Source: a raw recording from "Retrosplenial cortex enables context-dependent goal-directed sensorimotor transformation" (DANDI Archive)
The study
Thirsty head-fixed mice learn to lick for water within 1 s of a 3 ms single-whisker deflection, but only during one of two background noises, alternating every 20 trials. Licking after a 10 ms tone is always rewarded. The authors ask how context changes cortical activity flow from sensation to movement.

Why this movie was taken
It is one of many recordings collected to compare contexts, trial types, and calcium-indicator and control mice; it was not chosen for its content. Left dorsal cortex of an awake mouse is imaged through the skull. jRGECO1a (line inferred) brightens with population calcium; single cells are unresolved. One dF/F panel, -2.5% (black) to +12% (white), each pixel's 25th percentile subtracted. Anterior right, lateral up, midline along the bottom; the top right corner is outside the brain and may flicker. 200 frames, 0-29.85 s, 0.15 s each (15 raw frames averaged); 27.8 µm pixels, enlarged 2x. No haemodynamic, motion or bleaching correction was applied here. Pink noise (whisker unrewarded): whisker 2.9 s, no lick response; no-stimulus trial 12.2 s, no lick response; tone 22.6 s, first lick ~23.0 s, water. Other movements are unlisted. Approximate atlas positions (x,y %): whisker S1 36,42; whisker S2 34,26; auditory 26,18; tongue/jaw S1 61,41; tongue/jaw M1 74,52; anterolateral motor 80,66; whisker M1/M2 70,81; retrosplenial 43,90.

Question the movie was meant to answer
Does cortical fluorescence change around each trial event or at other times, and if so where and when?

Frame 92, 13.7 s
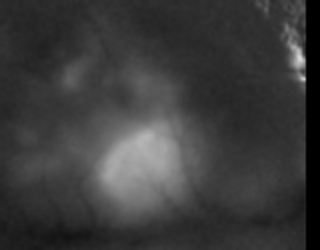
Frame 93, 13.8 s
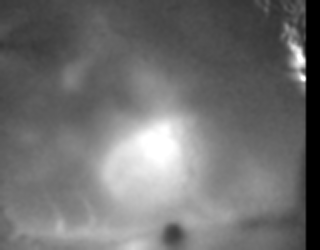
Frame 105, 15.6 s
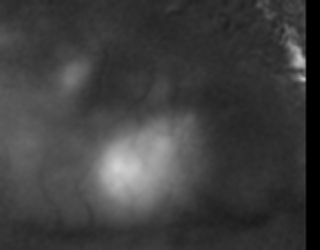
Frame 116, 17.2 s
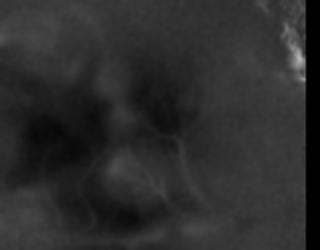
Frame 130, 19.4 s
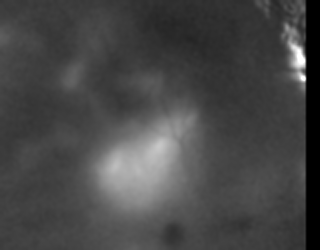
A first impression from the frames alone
A small remote patch acts as a satellite of the limb/trunk block. Seen: the patch brightens and dims with the limb/trunk block at 13.7-16.5, 19.1-19.5 and 28.2-29.9 s, and is faintly visible at 23.9 s. Cortex between the two stays dimmer. It sits medial to the patches that flare behind the auditory position. My notes record a correlation of about 0.9 here and 0.85 in another recording of this mouse. Known: S2 and posterior association areas have body maps linked to S1. Inference: it may be a limb field of posterior S2 or association cortex sharing thalamic input or driven by S1. The background does not list it. At 27.6 s the forelimb wedge is strong but the patch is indistinct, so it may prefer the hindlimb/trunk end.

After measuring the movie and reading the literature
Small patch likely hindlimb S2, a known map
A small spot at the side of the mouse cortex brightens with the presumed hindlimb/trunk part of the main touch map in five calcium recordings from four mice (weakly in one mouse), most likely because it is the hindlimb part of the well-known second touch map, although no limb was touched to prove it.

What is untested comes first. No limb was touched, body movements are not listed and nothing was silenced, so the body part, the area's name and the cause are inferences.

What is seen is a small lateral spot that brightens with the limb/trunk block of S1, in 3 of 3 events the first reader named. Against its own surround it follows the posteromedial end at r=0.87; cortex between reaches 0.46 and the time-shift null 0.29. Partial r is 0.82 for the posteromedial end, where hindlimb and trunk should lie, and 0.12 for the anterolateral end. Coupling is not strict: at 23 and 27.7 s the block was bright and the spot weak, and at 17.7 s the spot stood out while the block was quiet.

It appears in 5 of 5 indicator recordings from 4 mice, weakly in PB188. The first reader's raw correlation is not diagnostic: the calcium-insensitive mouse gives 0.79. At the patch site that mouse shows no focal link (0.08). When a focus was chosen in one half of a clip and tested in the other, 9 of 10 indicator folds passed; one main-movie fold failed. The control passed marginally in 2 of 2 folds, at other places, so a small non-calcium contribution remains possible with one control clip.

A second, more anterior and lateral spot follows the anterolateral, presumably forelimb, end of S1: 9 of 10 indicator folds, 0 of 2 control folds. The two spots still share signal (r 0.28-0.75), but their preferences differ. This order matches S2: in agouti the forelimb lies in front, the hindlimb caudal and lateral beside auditory-responsive cortex, with homotopic S1 links. In mouse, S2 is a mirrored map whose whisker responses track S1 (the nearest known paper). I give hindlimb S2 about 75%. A neighbouring association or auditory-border field is the main rival: tone responses peak clearly elsewhere in only 2 of 4 movies with a tone.

Averaging to 0.15 s removes any order between S1 and the spot. Filtering sharpens the spot but did not create it, since it is visible unfiltered. Uncorrected blood and motion could add to it.

The passages read of the source paper do not describe this pairing. Little is new: the principle is known anatomy, and what remains is that unstimulated clips from awake task mice can separate two limb-related lateral spots. That may help keep limb signals near auditory cortex from being read as sound or whisker responses. Paw touch, raw-rate imaging and more control clips would decide it.

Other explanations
1. Posterior association or auditory-border field, not S2 proper (about 15%). For: S2's caudal border neighbours auditory-responsive cortex in agouti; in PB178 the weak tone-time lateral peak (0.54%) lies on the patch (0.49%), and in the second PB176 movie the patch has 0.46% against a peak of 1.16%. Against: main 0.31% v 1.63%, PB189 0.21% v 1.77%. Separation is clear in 2 of 4 tone movies; each has one tone.
2. Blood, motion or stray light (about 6%). For: no correction; raw r 0.79 in tdTomato; marginal held-out posteromedial foci in 2 of 2 tdTomato folds. Against: those lie elsewhere; at the patch partial r 0.08 and amplitude 0.08%; no anterior focus in 0 of 2 folds. One control clip only.
3. Global arousal alone (about 3%). Against: partial r 0.82 and 0.69 after removing global and anterolateral signals in the two PB176 movies.
4. Whisker S2 (about 1%). Patch partial r with whisker S1 is -0.06, -0.09, -0.01, -0.39, -0.24 in 5 indicator movies. The patch did rise after whisker stimuli in some (0.61%, 0.32%, 0.34%; main -0.12%, PB188 0.15%), where movement also occurred or is unlisted.
S1 drive versus shared thalamic or movement input is a question of mechanism, untestable at 0.15 s.

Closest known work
NEAREST: PMC6972923 (passages opened), mouse voltage-dye imaging. Same: lateral, mirror-ordered S2, S1 and S2 amplitudes correlated trial by trial, body map drawn in one animal and agreeing with Carvell & Simons 1986 (not opened). Differs: anaesthetised, stimulated, mostly whiskers.
PMC6339897 (passages opened), agouti: forelimb S2 anterior to hindlimb S2, hindlimb caudal and lateral, auditory-responsive border, homotopic S1-S2 links; states such links in mouse. Differs: species, electrodes and tracing.
PMC4909937 (passages opened): awake mouse hindlimb seed maps; reports remote islands in motor cortex, not S2; hindlimb correlation in GFP mice (r=0.3) is a caution.
PMC6814845, PMC5328594 (passages opened): limb stimulation and S2 regions, no such patch in passages read.
PMC4770424: auditory fields. PMC10097678: forelimb wide-field mapping.
Left as new: only that two limb-related lateral foci can be separated from unstimulated 30 s clips in awake task mice.

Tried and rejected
Raw correlation: tdTomato gives 0.79. Patch-seed maps after global regression outside PB176: broad, global-removed r only 0.19-0.29 in the other three indicator mice, 0.28 in the second PB176 movie and 0.34 in tdTomato, so that test did not support specificity outside the main movie. High-pass plus partial correlation was chosen after this; the held-out test was added to limit selection bias.
Fixed coordinates fail across mice; PB188's automatic peak (51,31) does not sit at its chosen patch site.
Spatial high-pass creates negative surrounds; the patch is visible in unfiltered frames.
Processing: 15-frame averaging hides lag and may merge successive activations; the dorsal view mixes depths and scatters light; percentile subtraction shifts each pixel by a constant and cannot create correlation; a 30 s excerpt chosen without regard to content gives few events. None would readily make a repeated compact remote focus, but uncorrected blood and motion could contribute.
S1 ends were placed by eye; forelimb/hindlimb labels come from position.

